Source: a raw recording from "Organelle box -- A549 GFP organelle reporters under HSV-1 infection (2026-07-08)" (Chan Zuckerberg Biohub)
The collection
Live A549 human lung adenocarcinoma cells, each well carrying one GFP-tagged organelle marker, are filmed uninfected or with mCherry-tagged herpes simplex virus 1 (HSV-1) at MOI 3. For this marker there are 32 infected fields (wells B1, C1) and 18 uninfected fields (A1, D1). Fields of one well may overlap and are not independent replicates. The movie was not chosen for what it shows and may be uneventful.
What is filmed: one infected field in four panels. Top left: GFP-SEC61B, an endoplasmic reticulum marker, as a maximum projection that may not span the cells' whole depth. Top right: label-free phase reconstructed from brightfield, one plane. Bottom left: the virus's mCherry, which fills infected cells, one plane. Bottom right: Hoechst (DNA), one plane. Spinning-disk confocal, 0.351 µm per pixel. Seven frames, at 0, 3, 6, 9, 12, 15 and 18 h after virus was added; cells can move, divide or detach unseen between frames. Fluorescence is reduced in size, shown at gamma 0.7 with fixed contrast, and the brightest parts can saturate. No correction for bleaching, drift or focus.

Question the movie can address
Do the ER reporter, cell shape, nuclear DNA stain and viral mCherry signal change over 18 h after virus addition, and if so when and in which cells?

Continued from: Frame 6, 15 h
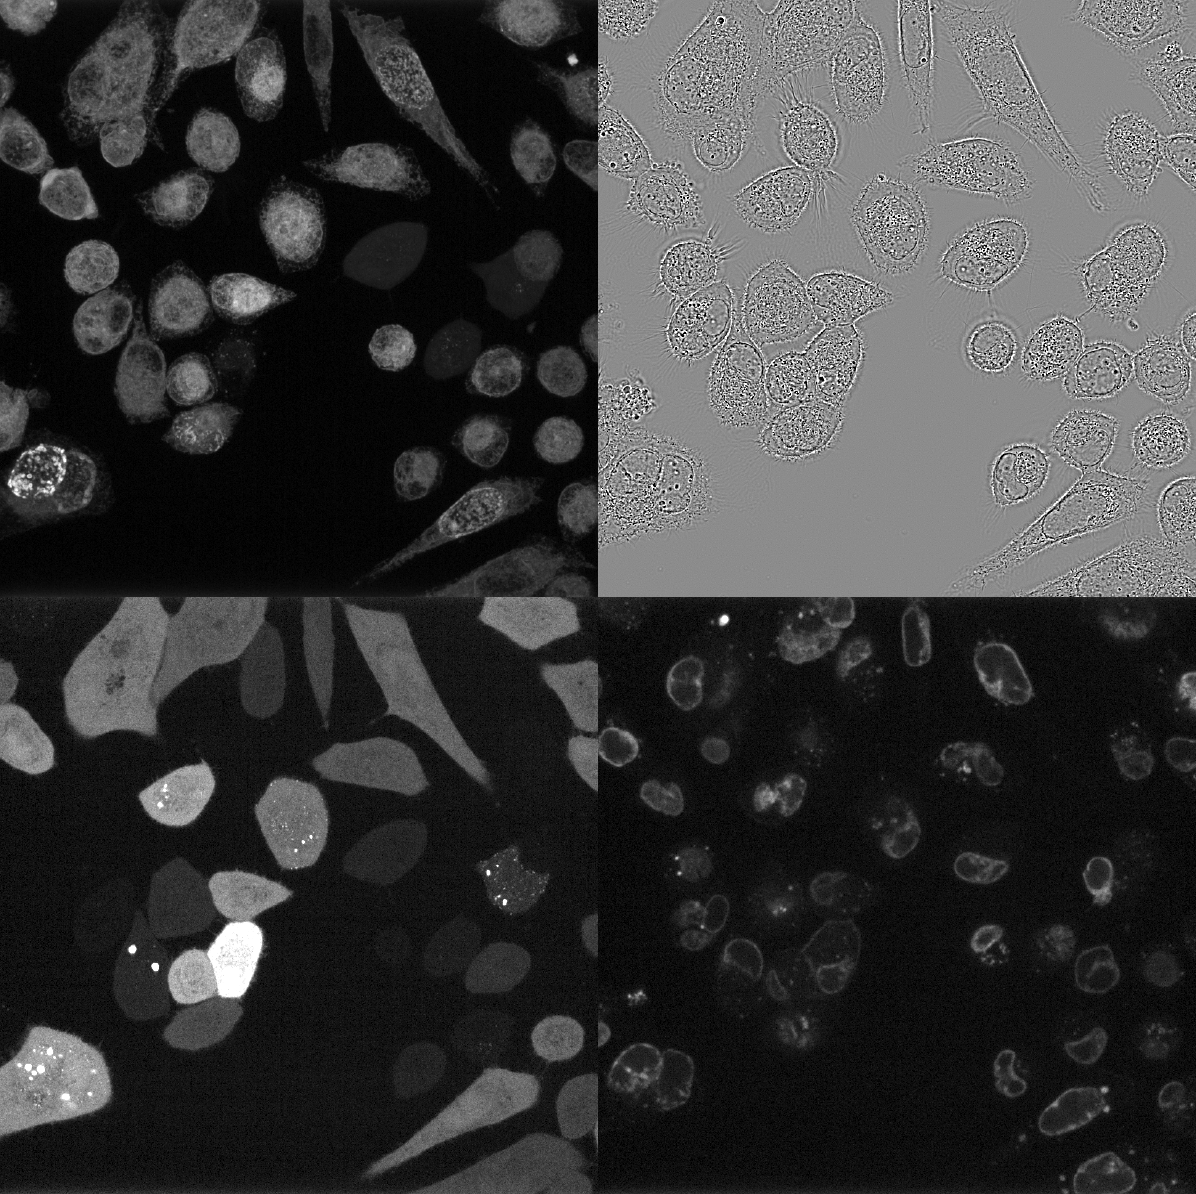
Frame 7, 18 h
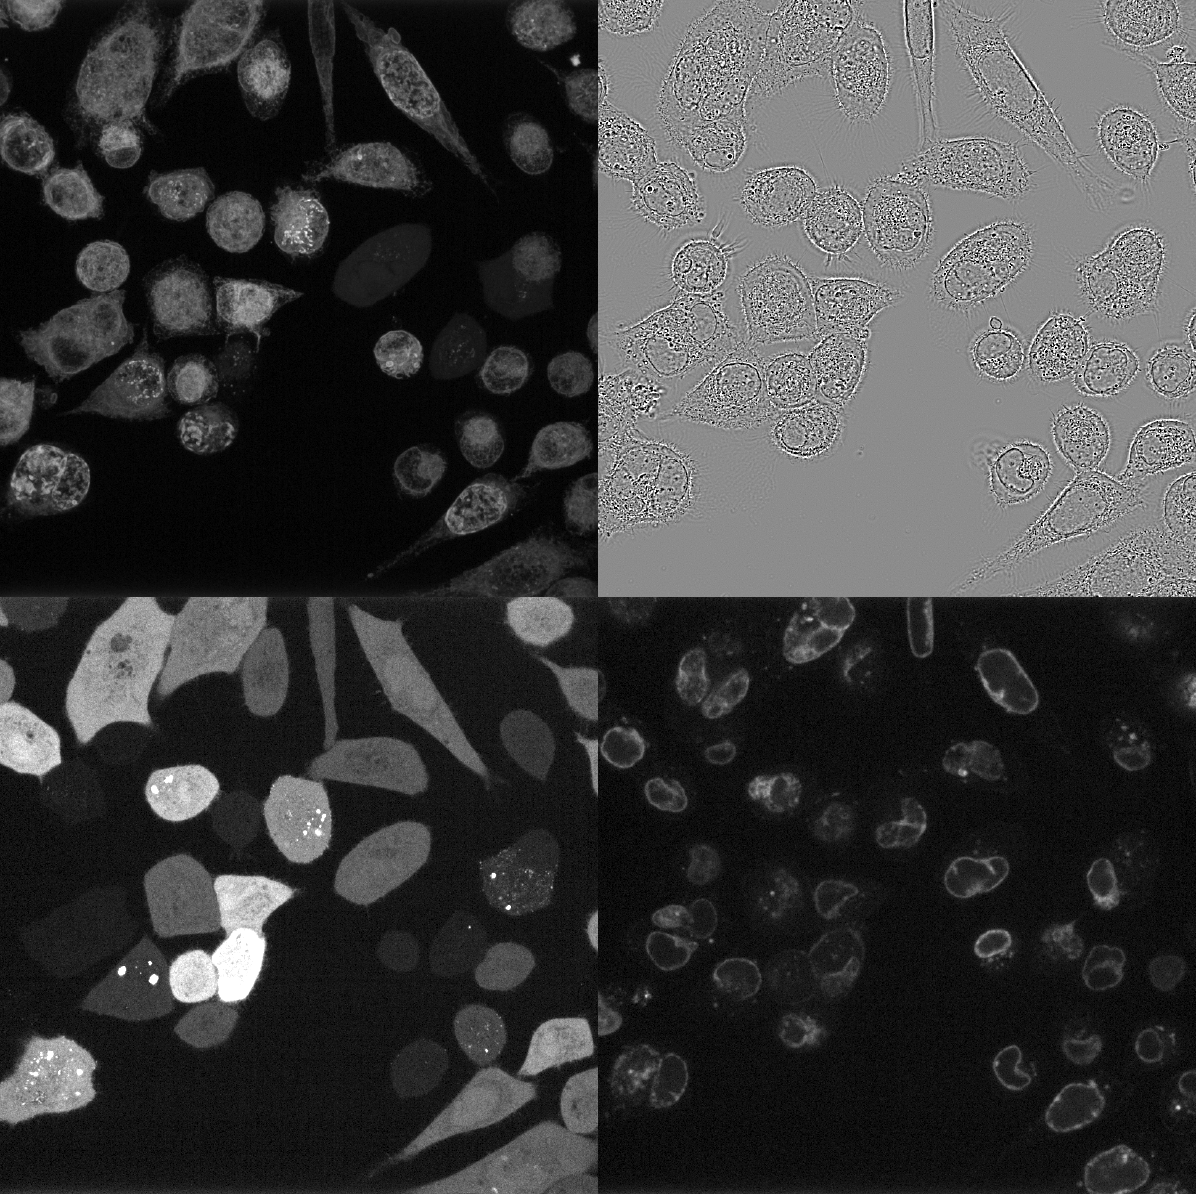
Infection deepens without visibly destroying most cells by 18 h. mCherry rises strongly in later starters, including the round neighbour and the pointed cell beside the saturated first cell, whose signal nearly doubles, but barely changes in the long upper cell and the upper spindle, where reporter production may be levelling off. In the reporter-poor cell without large puncta, mCherry rises about sixfold as Hoechst outlines a larger, dark-centred nucleus, consistent with growing replication compartments. A few cells remain without detectable mCherry, among them two round ones whose nuclei show no rim.

ER reorganisation spreads. In the binucleate cell, coarse SEC61B patches now extend across both nuclei as the cell contracts. A central cell that already held mCherry puncta gains dense SEC61B patches as its puncta enlarge. The cell that elongated at 15 h, which also carries large puncta, gains patches over its nucleus, and the cell below the first one, which has none, shows still denser patches. Thus puncta are not required, and the bright pointed cell shows that high mCherry is not sufficient. Late viral remodelling of nuclear envelope and adjoining ER is likely; cell stress could contribute.

Several positive cells re-spread, including a formerly round one at the right, so rounding is not a one-way step toward death here.

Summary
HSV-1 enters the nucleus, expresses and copies its genome there, and uses the ER to make its glycoproteins; here that program unfolds unevenly across A549 cells. At 0 and 3 h the cells show no viral mCherry and keep perinuclear-to-lacy SEC61B networks. By 6 h two cells are positive, one has a Hoechst rim around a dark nuclear interior, and the population begins to contract and lose Hoechst signal. By 9 h about twelve cells are positive, several weakly, while many others contract, often without visible mCherry. By 12 h expression has roughly doubled in extent, and SEC61B condenses over one nucleus of the large binucleate cell. By 15 h most cells are positive and rimmed nuclei are common, probably because replication compartments displace host chromatin. By 18 h mCherry climbs further in later starters, and dense SEC61B patches appear in several more cells. Some contracted cells re-spread, and most cells remain intact, so widespread lysis is not seen by 18 h.

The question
All four features change. mCherry is absent at 3 h, in two cells at 6 h and in most by 15 h. Hoechst rims or dark pockets begin in the first positive cell at 6 h, reach the lower spindle, binucleate, long upper and one reporter-poor cell at 9 h, and are widespread at 15 to 18 h. SEC61B patches start in the binucleate cell at 12 h, extend to the cell below the first one, the long upper cell and the lower spindle at 15 h, and to others at 18 h. Contraction starts by 6 h, precedes detectable mCherry in many cells and can reverse: SEC61B-positive cells cover 68% of the field at 3 h, 47% at 9 h and 37% at 18 h. In two uninfected fields coverage instead rises to about 90%, no mCherry appears, the ER stays meshlike and rimmed nuclei are far fewer, while one infected field from a second well repeats all four changes. Infection is therefore the likely cause at population level. In single cells that rounded before mCherry, attribution stays weaker, and dye loss and focus contribute to the Hoechst changes.

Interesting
1. Reporter brightness does not predict cell state. At 15 to 18 h a weakly positive rounded cell at the lower right has a crescent of Hoechst, and two weak cells beside the bright cluster have ER patches by 18 h, while the bright pointed cell lacks coarse ones. Reporter output may be uncoupled from infection stage. Moderately sure; stain for ICP8, glycoproteins and ER stress markers in tracked cells.

2. Some cells hold large mCherry puncta, even where their diffuse signal is weak. These could be viral assemblies, aggregates or lysosomal mCherry. ER patches form in cells with and without them. The puncta are clear, their identity unknown; stain capsid and LAMP1, or use electron microscopy.

3. Cells in the cluster around the first positive cell turn on at 9, 12 and 15 h, suggesting local spread or merely delayed expression. Low confidence, because distant cells also turn on at 9 h. Add neutralising antibody or a replication inhibitor after entry, and test onset times for spatial clustering across fields; direct cell-to-cell spread may resist antibody.

